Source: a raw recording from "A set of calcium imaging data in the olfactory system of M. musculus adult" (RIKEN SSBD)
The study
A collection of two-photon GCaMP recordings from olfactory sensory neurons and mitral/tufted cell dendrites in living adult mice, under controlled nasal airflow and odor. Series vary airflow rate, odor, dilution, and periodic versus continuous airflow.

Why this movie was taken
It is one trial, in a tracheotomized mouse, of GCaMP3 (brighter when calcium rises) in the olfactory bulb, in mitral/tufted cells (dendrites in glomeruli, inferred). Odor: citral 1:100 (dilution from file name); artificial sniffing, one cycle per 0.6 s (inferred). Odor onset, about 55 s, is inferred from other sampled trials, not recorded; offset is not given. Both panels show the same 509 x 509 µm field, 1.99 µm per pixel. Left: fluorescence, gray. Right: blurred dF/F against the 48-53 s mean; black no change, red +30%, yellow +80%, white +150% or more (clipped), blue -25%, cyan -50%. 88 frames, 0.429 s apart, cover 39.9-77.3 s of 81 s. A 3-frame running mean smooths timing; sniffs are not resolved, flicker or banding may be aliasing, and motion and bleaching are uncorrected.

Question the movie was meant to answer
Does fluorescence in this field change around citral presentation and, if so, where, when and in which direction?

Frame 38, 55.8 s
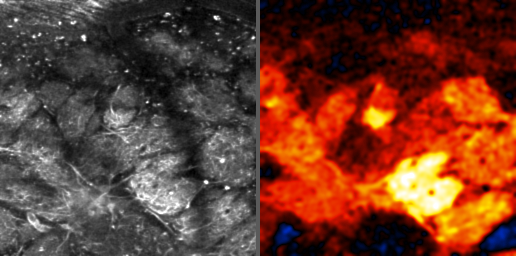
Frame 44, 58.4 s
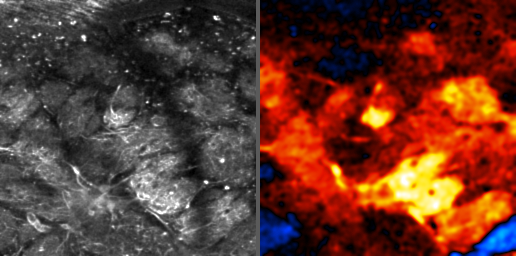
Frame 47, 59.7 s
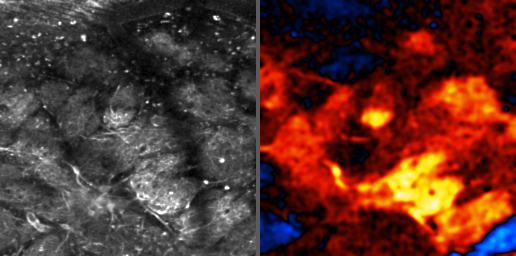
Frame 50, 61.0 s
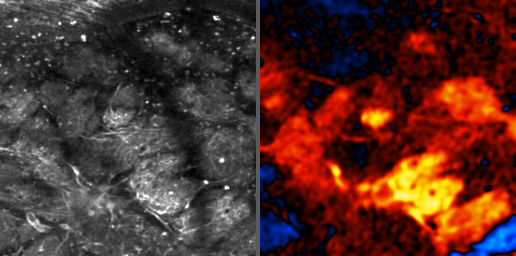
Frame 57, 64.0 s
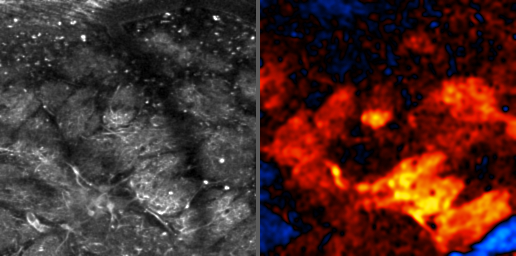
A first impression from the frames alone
A glomerulus falls below baseline during citral and its sniff-period flicker shrinks, then both return. Frames: signal drops to about -27% from 57.5 s and holds for about 9 s, flicker falls to about a third of its pre-odor size (notes), and level and flicker recover after the collapse. The upper central glomerulus keeps its flicker, and the corner's internal bright processes dim while puncta elsewhere do not. Inference: ongoing airflow-driven activity is being removed, not merely fluorescence lost. A -27% change also implies appreciable tonic calcium at rest. The route could be inhibition, less sensory release, or citral acting as a receptor antagonist or inverse agonist on airflow-sensitive sensory neurons.

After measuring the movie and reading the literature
A smell dims one glomerulus and its sniff rhythm
In one trial, while a lemony odor brightened 7 of the 9 other glomerular areas measured, one corner glomerulus dropped about 27% in calcium-indicator brightness and lost about three-quarters of its sniff-rhythm ripple for roughly 9 seconds, then regained both.

What is missing comes first. This is one trial with no second movie, no sensory-terminal imaging, no calcium-independent channel and no sniff-resolved sampling, so the cause of the effect is untested.

What is seen: of 10 glomerular areas measured, 7 brighten during citral, 1 barely changes and 2 dim. The strongest dimming, 1 of 10, is a glomerulus cut by the lower-right corner. It falls to -27% dF/F (about -39% with an offset removed) from about 55.5 s, holds flat for about 9 s and returns from 67.4 s with a short overshoot. The result survives choosing the region on one half of the plateau and measuring the other (-27.5%). A half-pixel shift would change it by about 1%; 53 of 59 puncta outside stay within 20%, while all 3 inside fall to about 0.39. Two nearby outside puncta do fall, to 0.76 and 0.80. Axial movement was not measured directly.

The corner's flicker goes 3.1 -> 0.68 -> 3.6% of baseline, more than brightness itself falls. The flicker peaks near the 0.667 Hz alias of the 0.6 s sniff. Row-by-row scanning gives a second check: 17 of 17 phase gradients have the sign of the aliased sniff and 15 of 17 lie nearer its value than that of a slow rhythm, though with wide scatter (-0.26 to -1.73 against -1.01 deg/row). A second glomerulus, lower left, dips 11% and keeps 24% of its flicker. One upper glomerulus keeps its flicker and another loses about a third. Three-frame averaging attenuates the ripple equally in all epochs, so it cannot have made the change, but it blurs timing.

Inference: ongoing, airflow-paced mitral/tufted activity is suppressed while neighbours are excited. The nearest paper opened, PMC8578712, describes such suppression in M/T tufts under artificial inhalation, surviving GABA-B block but not glutamate block; PMC11908152 finds it scales with excitation. What is left as new is only the pairing with loss of the existing sniff ripple, in one trial.

Against an adapting lateral inhibition: the corner's plateau is flat while excited areas decline. That fits complete silencing or a non-adapting receptor block in the nose (15%); this postsynaptic movie cannot separate them. Nor does ripple loss prove loss of airflow drive: in an illustrative indicator model a tonic drop alone leaves 0.49-0.87 of an unchanged ripple, against 0.22 observed, but near the sensor floor this argument fails. The first reader's alias-phase refutation does not apply, since phase does not change alias amplitude.

The probable source paper could not be read. An ordinary phenomenon, clearly measured in one glomerulus.

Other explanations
1) Sensory-neuron inhibition by citral (antagonist or inverse agonist): predicts joint loss of tonic level and ripple and a non-adapting plateau, as seen. No presynaptic imaging; no paper found on citral doing this. About 15%.
2) GABA-B or dopamine presynaptic inhibition: a check reports M/T suppression persists after GABA-B block; D2 untested. About 7%.
3) Indicator nonlinearity: cannot explain the level drop; with the model values tried it gives at most part of the flicker loss (0.29-0.87 against 0.22), except near the sensor floor, where it could explain all of it.
4) Lateral shift: at most about 1% for 0.5 px. Axial shift: not directly measured; steady puncta outside, the bright adjoining glomerulus and recovered structure (pre/post r = 0.95) argue against it. Laser or bleaching: neighbour +54%, drop reverses. Vessel absorption: not tested separately; a -27 to -39% drop confined to one glomerulus makes it unlikely. Together a few percent.
5) Alias phase change: a pure phase shift of a sinusoid does not change alias amplitude. Change of sniff period: other glomeruli keep a 0.65-0.68 Hz peak during odor.
6) Neighbour scatter: adds positive signal, so hides rather than makes a dip; pixels nearest the neighbour dip less (-23 vs -30%) and ripple more (0.92 vs 0.62).

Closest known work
NEAREST: PMC8578712 (opened passages): two-photon GCaMP6f in M/T apical tufts under artificial inhalation; odor-suppressed glomeruli, taken as inhibition of ongoing spiking; persists after GABA-B block, eliminated by APV+NBQX. Same: sign, compartment, method. Differs: odor, indicator. Left as new: only the pairing of the drop with loss of the pre-existing sniff ripple in the same glomerulus, in one trial, not seen in the passages read.
PMC11908152 (opened): awake M/T glomeruli; 125 of 915 purely suppressed, suppression scales with excitation. No sniff-ripple measure seen.
PMC6597857 (opened passages): inhalation-linked M/T suppression to odor and clean air; says about a third of M/T cells are reported suppressed. Cells, not glomeruli.
PMC3578271 (opened passages): INHIBITED glomeruli and juxtaglomerular cells, continuously active and slowed by odor, often returning rapidly at offset. OGB-1/Fura, other cell types.
PMC7378796 (opened passages): baseline sniff-locking in M/T calcium signals; cites Iwata 2017.
PMC13116878 (opened passages): glomerulus-specific basal activity driven by airflow and cholinergic input, stated to permit graded decreases to odor. Twitch-2B, awake.
PMC7335155 (opened passages): antagonism in OSN terminals and somata with mixtures; cites Inagaki 2020 on OSN inhibition in vivo. No citral found in the passages.
PMC7443284 (tried): not in the open collection.

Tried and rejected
ROI selection bias (held-out half -27.5%, geometric ROI -21.2%). Lateral drift (0.5 px gives about 1%). Saturated puncta hiding a change (42 of 47 unsaturated ones steady). Laser or bleaching (neighbours rise, drop reverses). Pixel noise (split halves). Slow real oscillation rather than aliased sniff (17 of 17 row gradients have the alias sign, 15 of 17 nearer its value). Flicker falling only in proportion to brightness (it falls two to three times more). Projection and averaging: the 3-frame mean passes only 0.18 of a 0.667 Hz ripple, the same factor in all epochs, so it cannot create the fall; it smears onset and offset, and the flicker windows exclude those. The fixed dF/F baseline and offset affect the size, not the sign. Not separable: residual corner ripple from neighbour scatter, nearly in phase. Positive control: the same measure rises 3-fold in excited tiles.

